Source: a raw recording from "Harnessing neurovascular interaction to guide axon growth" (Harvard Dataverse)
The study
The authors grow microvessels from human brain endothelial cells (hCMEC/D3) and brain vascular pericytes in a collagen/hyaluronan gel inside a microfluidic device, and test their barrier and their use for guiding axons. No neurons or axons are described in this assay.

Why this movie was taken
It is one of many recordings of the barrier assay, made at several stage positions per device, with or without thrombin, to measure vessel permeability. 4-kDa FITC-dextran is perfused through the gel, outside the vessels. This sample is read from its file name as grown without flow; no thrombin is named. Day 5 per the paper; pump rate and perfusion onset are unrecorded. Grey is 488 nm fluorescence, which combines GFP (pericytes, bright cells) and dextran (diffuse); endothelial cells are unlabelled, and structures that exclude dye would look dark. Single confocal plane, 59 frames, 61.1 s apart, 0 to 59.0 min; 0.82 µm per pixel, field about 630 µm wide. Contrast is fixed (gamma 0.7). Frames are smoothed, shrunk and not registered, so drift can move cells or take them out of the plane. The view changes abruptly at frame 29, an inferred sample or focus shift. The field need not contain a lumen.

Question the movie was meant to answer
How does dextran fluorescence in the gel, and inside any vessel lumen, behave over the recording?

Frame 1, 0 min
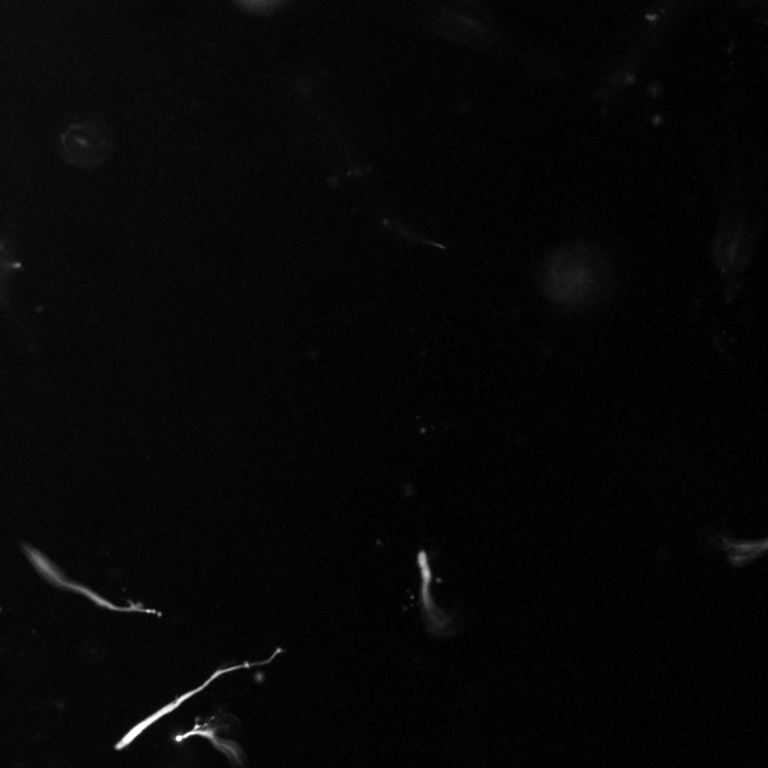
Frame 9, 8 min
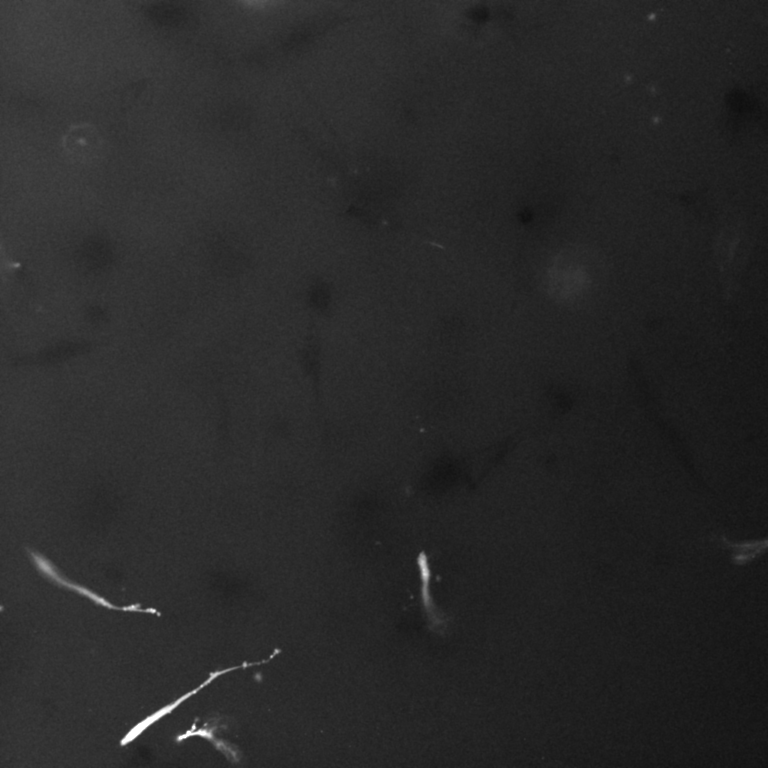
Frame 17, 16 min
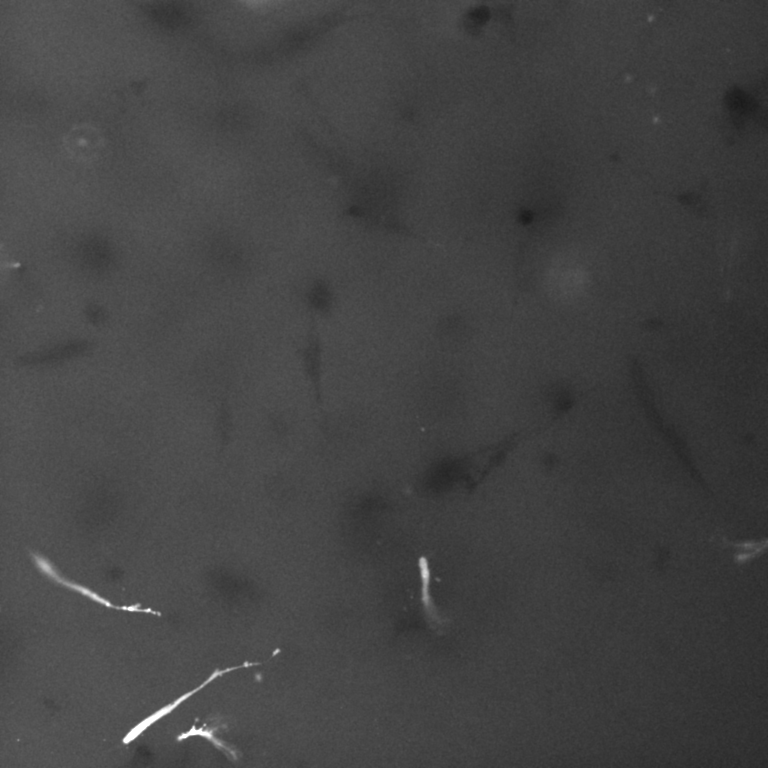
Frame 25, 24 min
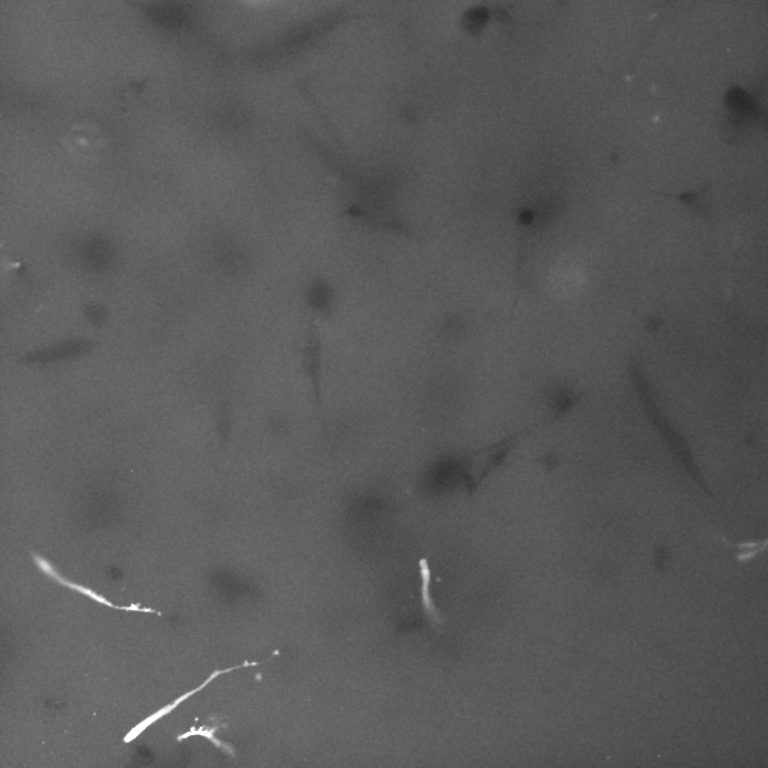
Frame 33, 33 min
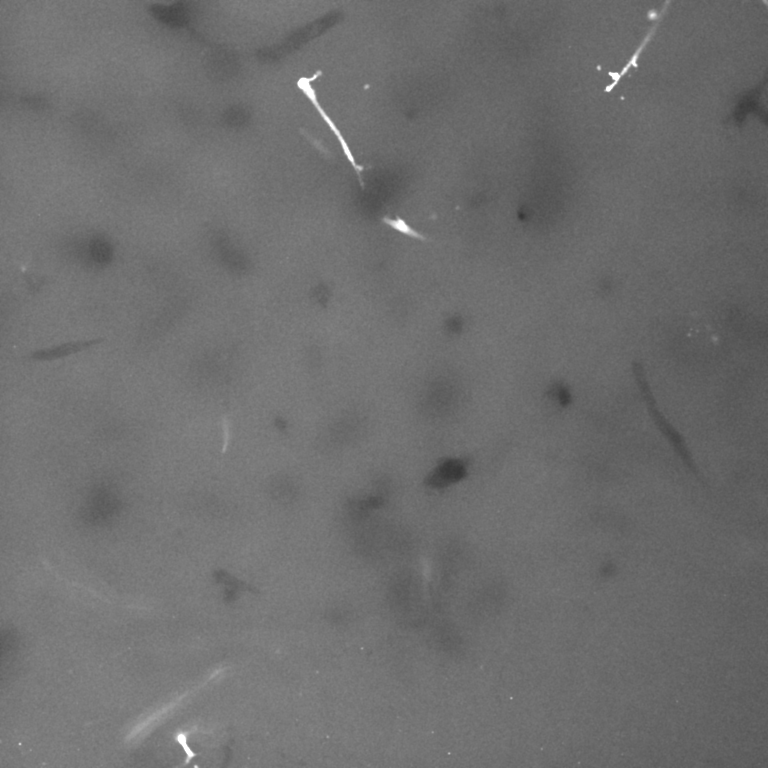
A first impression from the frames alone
A pericyte shortens and its thin process turns into beads as dextran reaches the gel. Seen: the smooth process becomes a row of beads from about 3 min. The thick end draws in along the cell's axis, about 8 µm by 24 min and fastest in the first 8 min. By about 14 min the tip bulb looks detached. The beads stay sharp and the focus is stable, so defocus alone is a poor explanation. Known: a thin process can bead when membrane tension or osmotic state changes or when the cytoskeleton fails. Inference: cytoskeletal collapse, a stress response or pinching-off of a fragment. The background describes no such response in this assay, and a pericyte change during the assay could itself alter the barrier being measured. The link to dye arrival is only a coincidence in time in one cell.

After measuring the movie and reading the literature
Three pericytes become restless as dye arrives
In one recording, three of the four vessel-support cells I measured began to change shape within minutes of dye reaching the gel, two of them forming beads or knobs in the same minute, but none of five other recordings clearly showed the same start, and the cause was not tested.

No control in this dataset can test the cause: there is no perfusion without dye, no imaging before perfusion and no z-stack. The synchronized switch also fails to repeat clearly in 0 of 5 other movies, so this is a description of one field.

The first reader's observation holds. A long pericyte's thick end moves 8.6 µm inward between frames 1 and 27 (6.4 µm by a second threshold), and its smooth process becomes beaded at frame 4. The beads change from minute to minute. The last stretch fades and a tip bulb looks separate, though it may be joined outside the plane.

It is not the only cell. Of four bright cells measured, two (A and D) change at frame 4, C follows over the next few minutes, and B was beaded from the start. Shape change rises about 3.5-fold in A, 5-fold in C and 8-fold in D. Real dye background added to early frames does not reproduce this. A's distal process returns to its early level by frame 25; C, D and A's proximal part stay above theirs, so calming is only partial. I call this blebbing from its look; that is inference.

Several measurements speak against a simple story. A and B shorten from frames 1-3, before the beads. A blurred spot dims between frames 3 and 4 and later recovers, so the plane probably moved a little at the key moment and drifted afterwards. Some inward movement could be tilt. Beads that keep changing are harder to explain that way. The source is a single plane without projection or averaging, and the processing is the same before and after the switch.

Dye rises in frames 2-5, so timing fits the start of perfusion, but also the start of imaging. Three fields of a sister device shift by about 3-6 pixels at frame 4 as dye climbs, so perfusion can move gels. Yet those fields show no clear beading switch, and six of six regions in the thrombin movie stay quiet. The sister device is mixed: one cell triples in shape change from a low base without visible beads, one is beaded from frame 1. Dye arrival is therefore not sufficient.

The paper reports permeability only in the passages read. The nearest paper opened shows brain pericytes shortening within an hour of simulated ischaemia. What remains new is near-synchronous beading in two cells, three with C, of one gel. Its trigger and mechanism are untested; it is mainly a caution for the assay.

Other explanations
1. Phototoxicity or handling stress (about 25%). For: A and B shorten from f1-3. Against: 6 of 6 thrombin-movie regions, also imaged each minute, do not rise; laser dose is not known to match. Untested.
2. Spontaneous blebbing or already unhealthy cells (about 25%). For: B, and one cell in dev3_04, are beaded at frame 1; only one field shows the switch. Against: A, C and D are quiet in f1-3, and A and D change together.
3. Axial shift or gel tilt (about 10% for the beads, about 20% for the inward-moving ends). For: the spot changes at f3-4 and recovers by f26; axial drift is obvious in f29-59; sister gels jump at frame 4. Against: sharp beads keep changing in later frames. No z-stack, so not excluded.
4. Dye noise (under 2% for A, C, D): control negative.
5. FITC-dextran itself (under 5%): 4 of 4 other fields with visible dye rise lack a clear switch.
6. Cytoskeletal collapse or fragment release (the first reader's inference): untested. The bulb may still be joined out of plane.

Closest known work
Nearest opened: PMC12202568 (passages): cultured brain pericytes, imaged at 1-min intervals, contract in under 1 h of simulated ischaemia, about 7 h before death. Same: fast pericyte shortening under stress in vitro. Differs: ischaemia and cell area on coverslips, not perfusion of a gel; the search for bleb or bead gave no passage describing them. Left as new: only near-synchronous beading in 2 cells (3 with C) of one field near dye arrival.
Abstracts only, not opened: PMC6701129 and PMC9057602, ischaemia-induced capillary pericyte contraction, no beading described; PMC4490561, beads-on-a-string protrusions shed by apoptotic monocytes, similar look, different cell and cause; PMC9053814, plugin for measuring blebbing in confined cells.
No paper on pericytes blebbing at the start of gel perfusion was found in 6 searches.

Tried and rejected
First metric with local phase correlation gave false spikes where gels jumped or cells left the crop; replaced by whole-field registration with a ±2 px local search. dev3_07 c2 rises to 0.76 and dev3_04 c3 to about 0.16, but both are dim under growing dye and c2 loses contrast; not counted, though no noise control was run. dev3_07 c1 triples from a low base without visible beading at onset; this leaves a weak similar response there possible. Late thinning and an isolated end in dev3_07 (frames 30-50) are not locked to dye arrival. dev3_11 is mostly blurred and a weak test: cell 4 spikes once (0.036) at the gel shift and returns to about 0.01; object 15 at the frame edge spikes to 0.130. Zigzag edges in highHA_04 are scan artefacts. Main frames 29-59 not used because of axial drift. Processing: the movie is a single plane, with no projection or time averaging; smoothing, shrinking and gamma are the same in smooth and beaded frames, so they cannot make the switch alone. The background was linearised before the noise control. A's body is saturated, so its interior is not measured. One-plane sectioning of a tilted or wavy process could make gaps, and this is not excluded. Cells and crops were chosen by hand, not blind.

